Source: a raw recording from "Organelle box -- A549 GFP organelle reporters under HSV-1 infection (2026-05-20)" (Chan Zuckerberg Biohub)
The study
Live A549 human lung adenocarcinoma cells, each well carrying one GFP-tagged organelle marker, are left uninfected or infected with mCherry-tagged herpes simplex virus 1 (HSV-1) at MOI 3 and imaged on a spinning-disk confocal. The collection lets organelles be compared with and without infection.

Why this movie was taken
It is one of 9 uninfected control fields from well D3, for comparison with 16 infected fields from well C3 carrying the same marker. Four panels show one field: top left, GFP-tagged COG8 (Golgi apparatus marker), a maximum projection that may not span the cells' whole depth; top right, label-free phase, one plane; bottom left, the channel for the virus's mCherry, one plane (no virus was added here); bottom right, Hoechst (DNA), one plane. There are 8 frames, at 0, 3, 6, 9, 12, 15, 18 and 21 h after virus was added to the infected wells; 0.349 µm per pixel. Cells can move, divide or detach unseen between frames. Fluorescence is shown with gamma 0.7 and fixed contrast; the brightest parts can saturate. Bleaching, drift and focus are not corrected. Fields of one well may overlap and are not independent replicates. The field was not chosen for what it shows.

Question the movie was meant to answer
Without virus, do the COG8 signal, the nuclei and the cell layer change over 21 h, and if so, how?

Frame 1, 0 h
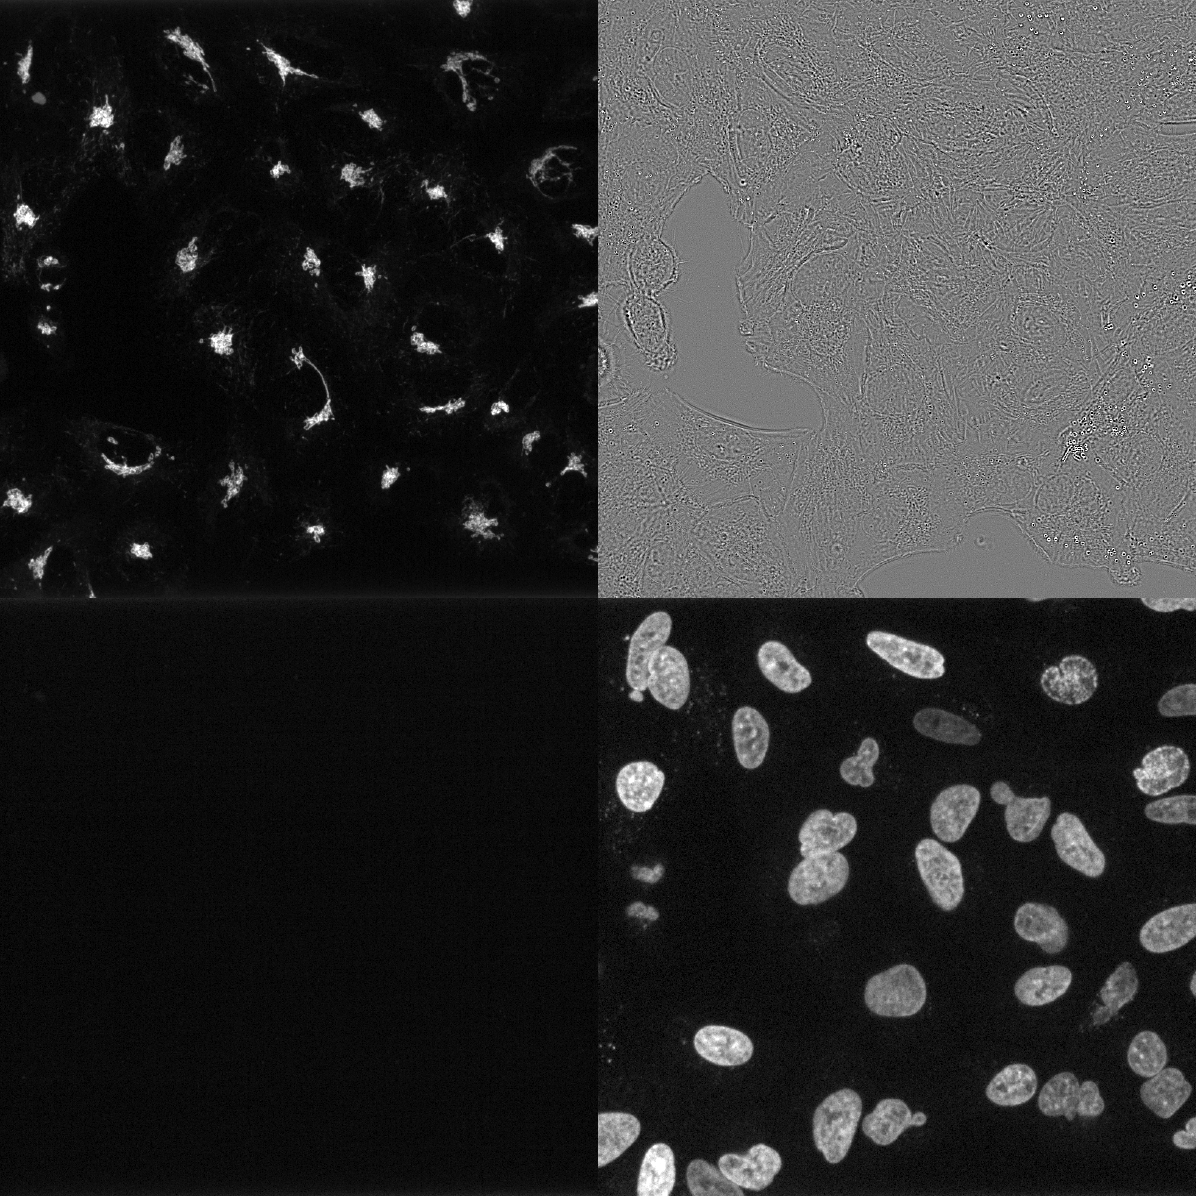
These A549 cells carry GFP on COG8, a subunit of the conserved oligomeric Golgi complex, which in other work tethers vesicles recycling Golgi enzymes back between cisternae. In interphase, microtubules and dynein normally gather Golgi stacks into one ribbon beside the centrosome; at mitosis the ribbon is dismantled, then rebuilt in each daughter. HSV-1 can disperse the Golgi, so this uninfected field tests how much Golgi, nuclear and cell-layer change arises from growth, division and imaging alone.

At the start, the cells form a flat, spread sheet with open gaps, and most hold a compact COG8 cluster against the nucleus. Some ribbons are drawn into arcs or strands, within the normal range of shapes. The population is cycling: at the edge of the left gap, two rounded sister cells are finishing division, each with small, dense chromatin flanked by separate COG8 patches, as expected when the Golgi reassembles in telophase. Two cells near the upper right have coarse, speckled chromatin, and their Golgi is spread around the nucleus; they are probably entering prophase. Several nuclei are lobed or budded, and a few have what may be micronuclei, consistent with an aneuploid cancer line. The mCherry channel is essentially dark, as expected without virus.

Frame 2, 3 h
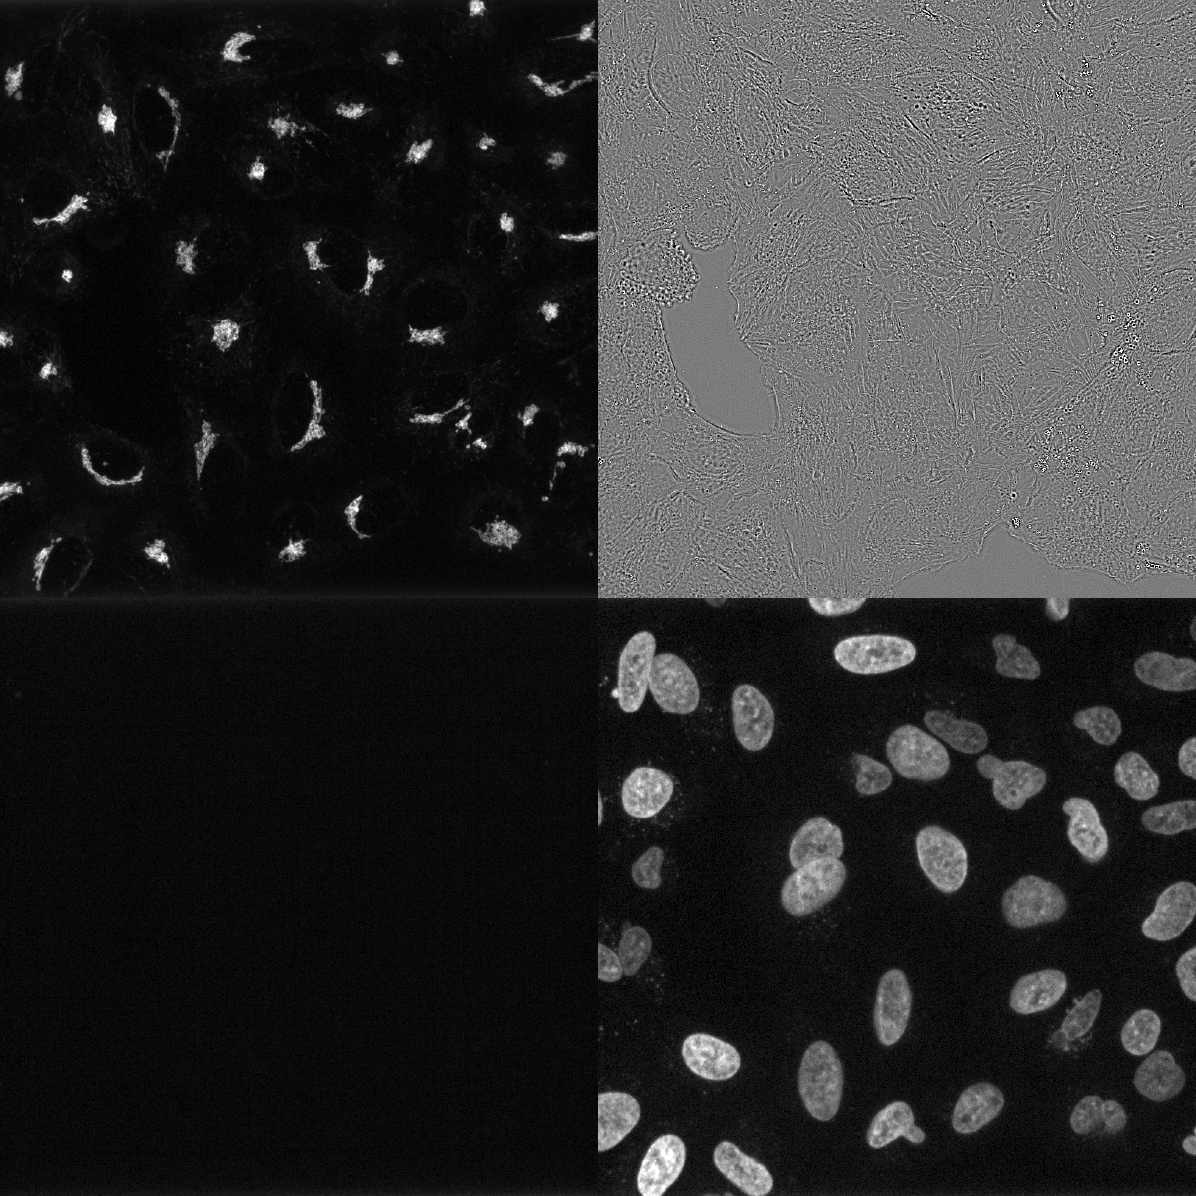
The cells have completed another round of division, and their Golgi has reassembled within 3 h. Where the two cells with speckled chromatin and dispersed COG8 lay, there are now four smaller, dimmer, smooth-chromatin nuclei, several beside a small compact COG8 cluster. This supports the prophase reading, though mitosis itself fell between frames and the pairing of sisters is inferred. The telophase pair beside the left gap has entered interphase: their chromatin has decondensed, and the scattered patches appear gathered into compact clusters, probably by dynein. The upper sister still looks raised and granular, while the lower has flattened.

Neighbouring cells are spreading or migrating into both gaps, which have shrunk. Interphase Golgi is also reshaping: one compact ribbon has stretched into an arc along its nucleus, and a thin strand joining two clusters has apparently filled into a thick crescent. Such elongation therefore occurs without virus. Lobed nuclei persist, so they are not simply mitotic stages, and mCherry stays dark.

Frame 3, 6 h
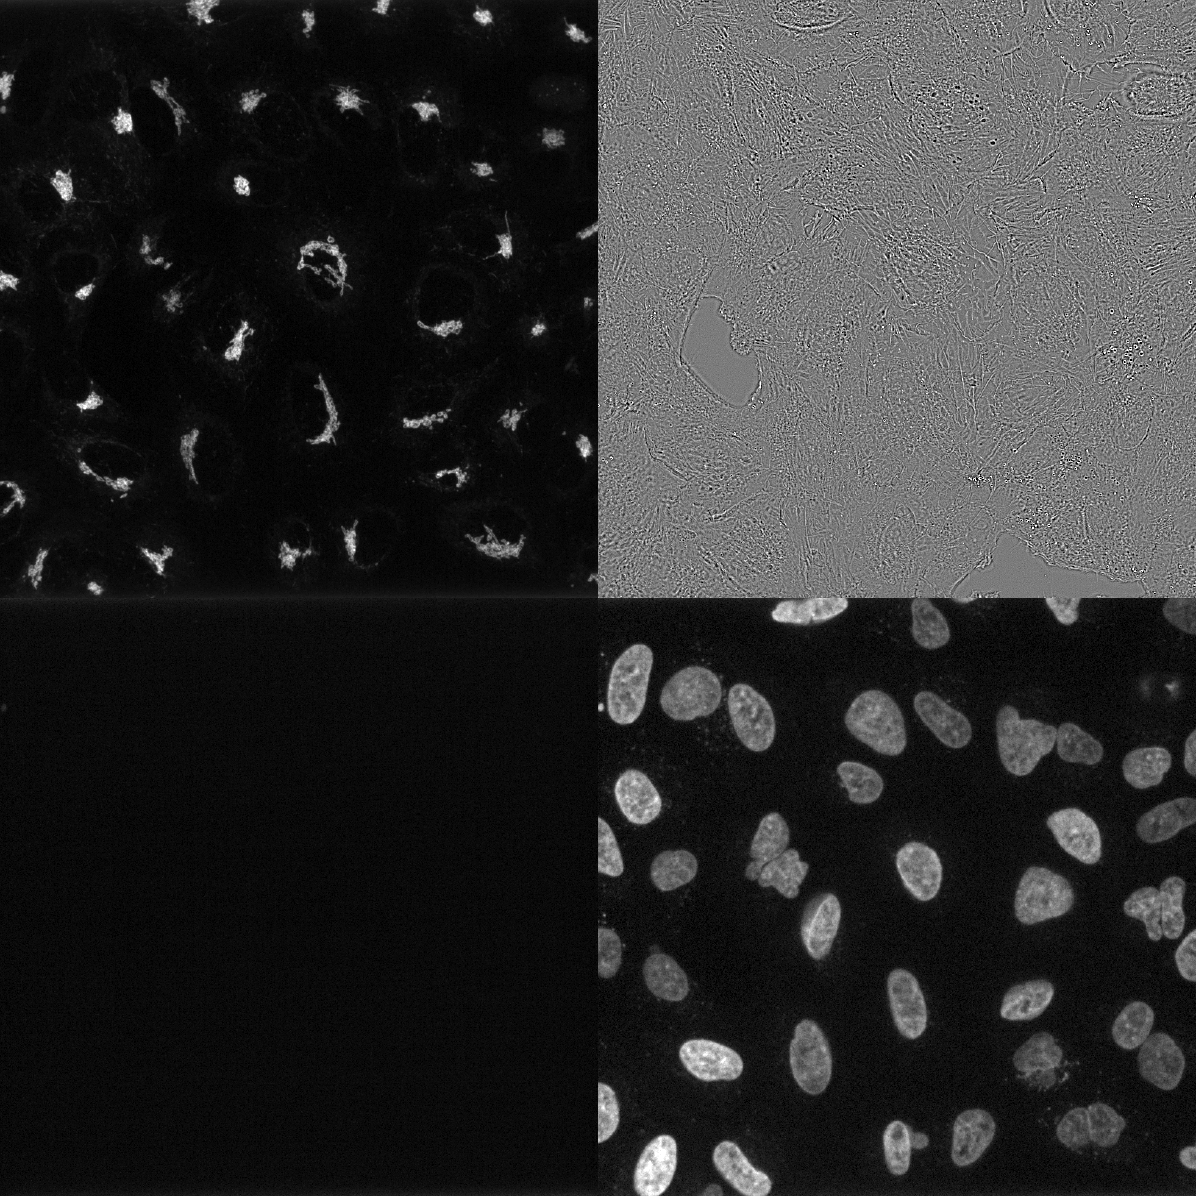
A cell near the upper right corner is now in mitosis and has dismantled its Golgi. It has rounded up, its COG8 arc has given way to a faint even haze, and its DNA appears only as two weak patches, probably chromosomes lying above the Hoechst plane. In other work, mitotic kinases unlink and vesiculate the stacks, which fits this loss.

Two more divisions probably fell between frames: a pair of lobed nuclei now sits left of centre and another near the right edge, where there were fewer nuclei before. The left-hand pair has two dim, ragged COG8 patches, as if ribbon reassembly is incomplete. So irregular nuclei may partly reflect recent mitosis.

In a central interphase cell, two clusters flanking the nucleus have joined into an open loop, showing that the ribbon can spread around a nucleus without virus. The upper sister by the left gap has flattened, and spreading neighbours have narrowed both gaps. mCherry remains dark.

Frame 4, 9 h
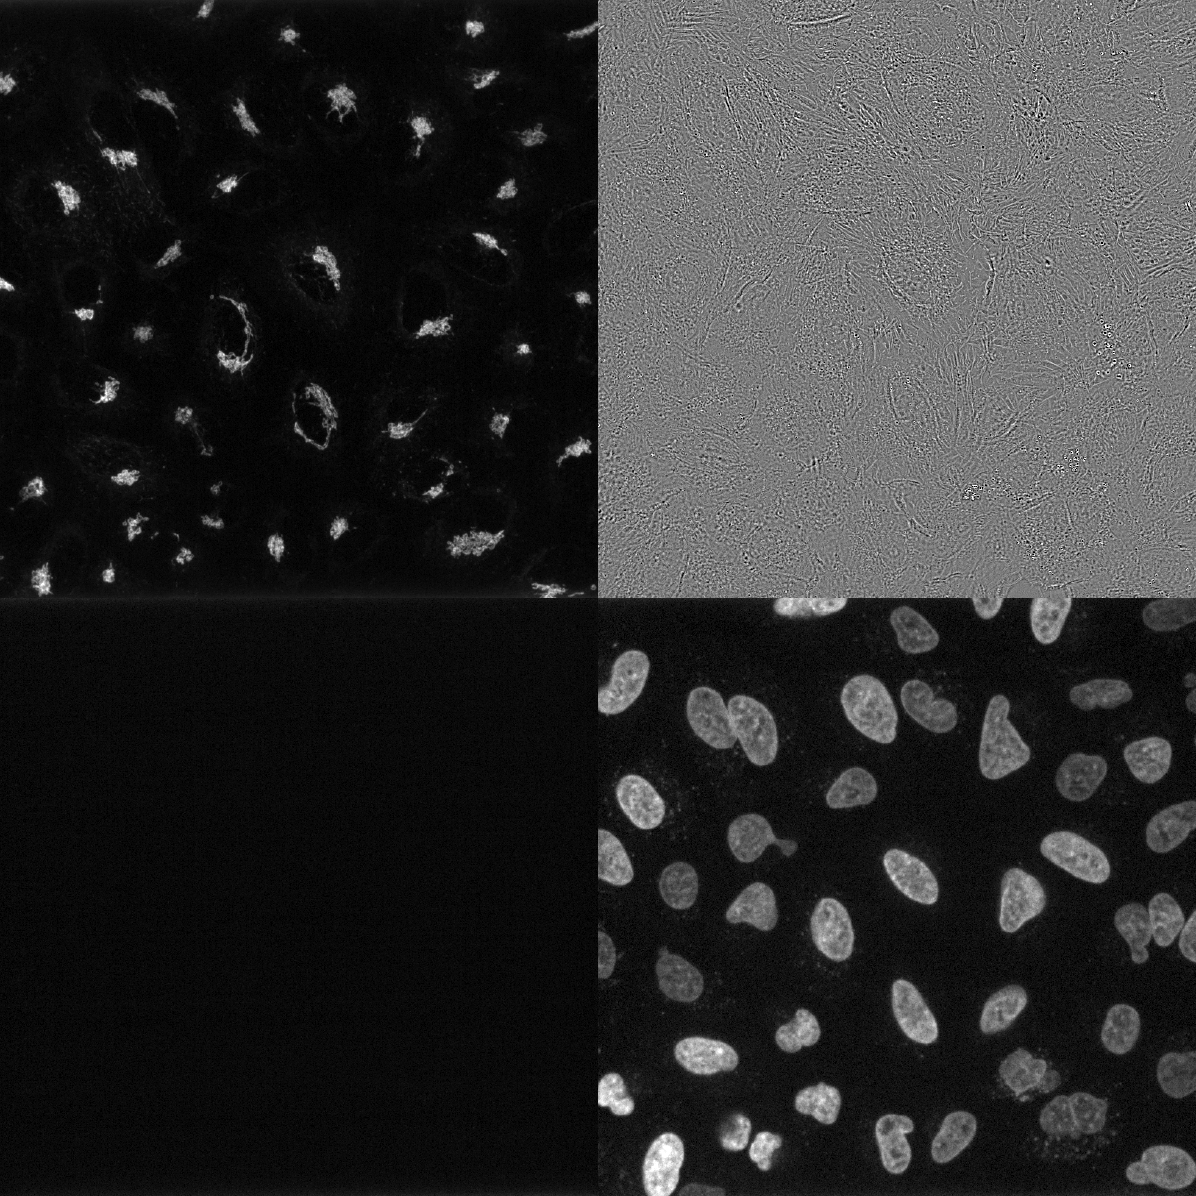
The cells keep dividing and rebuilding their Golgi. Two interphase cells at lower left have each given way to a pair of small, lobed nuclei beside fragmentary COG8 patches, as expected soon after mitosis, when mini-stacks have not yet joined. The rounded mitotic cell near the upper right corner has flattened, and a nucleus with compact COG8 there is probably a daughter. The left-of-centre sisters have moved apart. Their ragged Golgi is now compact and their nuclei smoother, though one keeps a stalked bud. So lobing partly resolves after mitosis.

Interphase ribbons remodel in both directions: the central loop has largely regathered into a crescent with thin strands, while a neighbour's compact cluster has opened into a loop and another cell's arc has become a ring. Perinuclear spreading is therefore reversible and cell-by-cell, unlike a field-wide dispersal.

Spreading cells, perhaps helped by division, have closed the left gap and nearly closed the lower one. mCherry remains dark.

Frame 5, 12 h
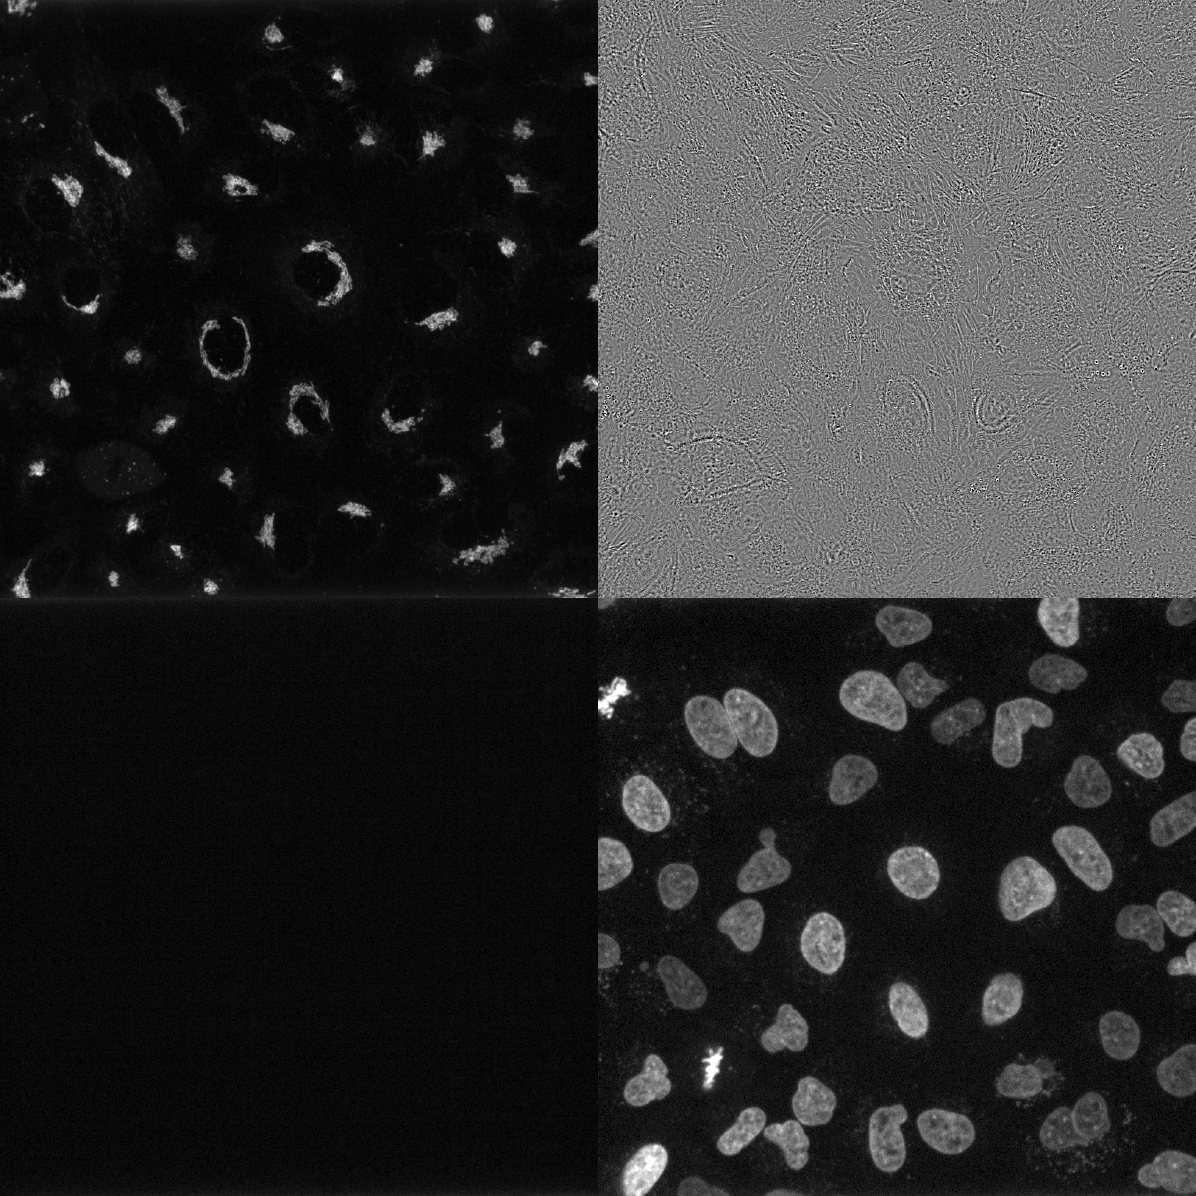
Two cells are now in mitosis, caught with their Golgi in different states. At lower left, an interphase cell has lined its chromosomes into an edge-on metaphase plate, and its compact COG8 cluster has given way to a faint cell-wide haze with a few puncta. At the left edge, another cell has condensed its chromosomes but keeps scattered COG8 fragments, perhaps because it is at an earlier stage. Dispersal is thus tied here to condensed chromatin in individual cells.

The young lower-left sisters have regathered their COG8 fragments into compact clusters, and their nuclei have enlarged and smoothed. Near the top centre, two dim nuclei with small clusters replace one lobed nucleus and its larger Golgi, probably a division between frames. However, some lobes and the stalked bud persist, so not all irregularity resolves.

The central cell's crescent has broadened into a C and its neighbour's loop has thickened into a near-complete ring, while another ring has opened into a horseshoe. mCherry remains dark.

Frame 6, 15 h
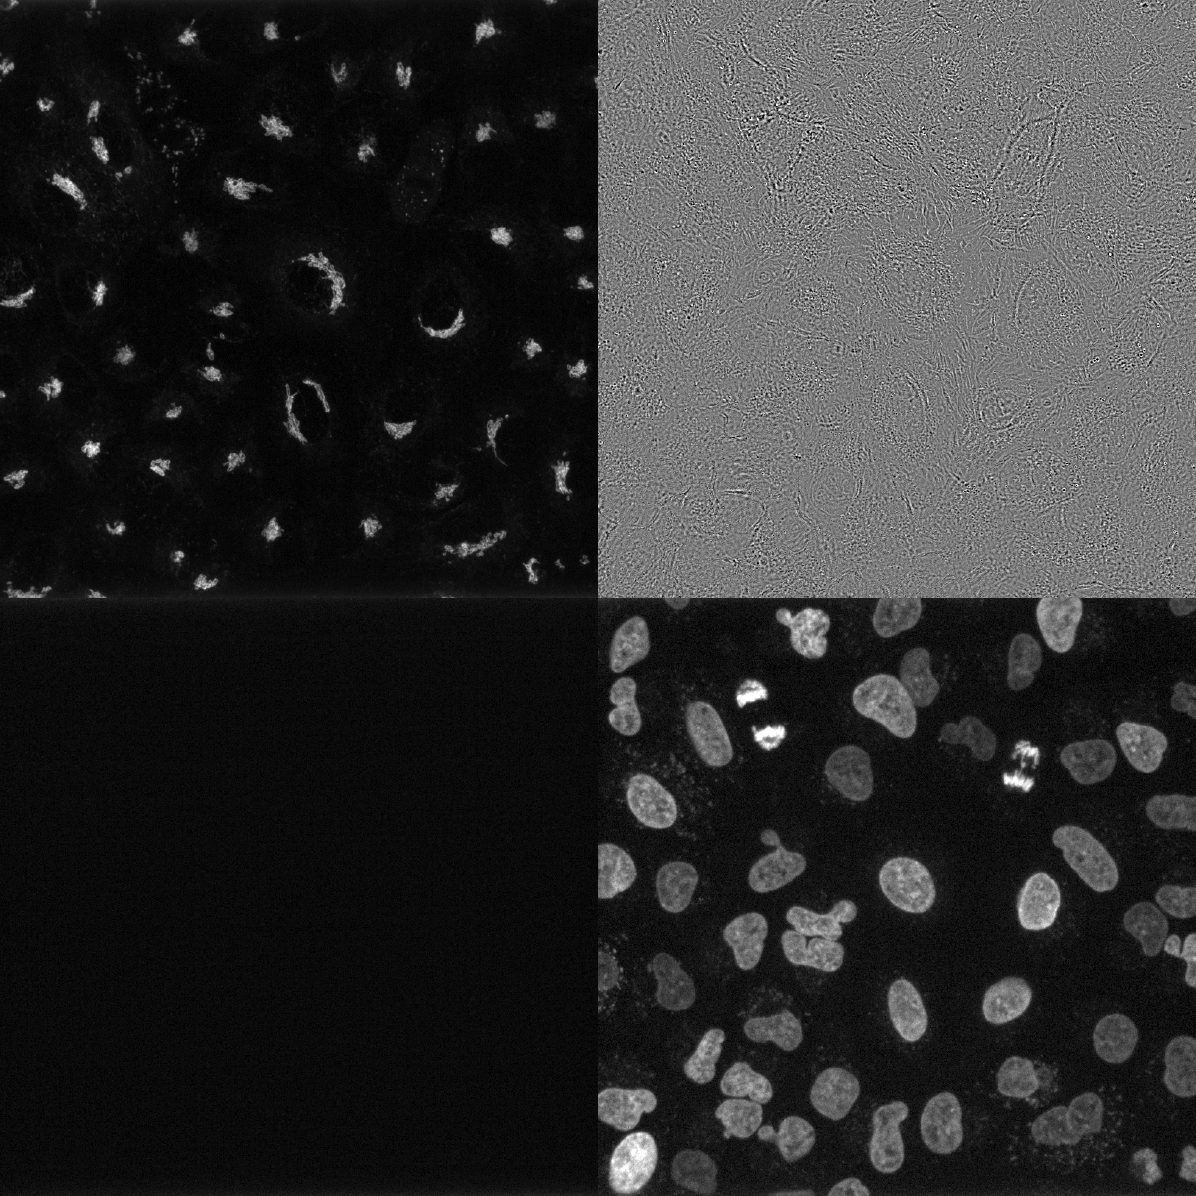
The population keeps cycling, and two cells are now separating their chromosomes. In the upper-right cell, the chromatin masses are about 11 µm apart and sister chromatids still trail arms, as in earlier anaphase; COG8 is a faint cell-wide haze with few puncta. In the upper-left cell, the masses are about 16 µm apart and many COG8 fragments are scattered around them. This fits mini-stacks re-forming late in mitosis, though cells may also differ in how fully they disperse their Golgi. Both held fairly compact ribbons at 12 h.

Both 12 h mitotic cells have probably finished. Two new nuclei lie at lower left and two near the left edge, with compact COG8 beside them, so reassembly took under 3 h. The cell with the near-complete ring has apparently divided too, leaving two tightly apposed, lobed nuclei with small COG8 patches, and another lobed nucleus at the lower right corner has become two with fragmentary COG8. The ring may have been a pre-mitotic shape, but compact ribbons preceded both anaphases and loops elsewhere regathered without division, so ribbon shape alone does not predict mitosis.

In interphase cells, one compact ribbon has opened into a crescent, while the lower loop has thinned into two limbs. mCherry stays dark.

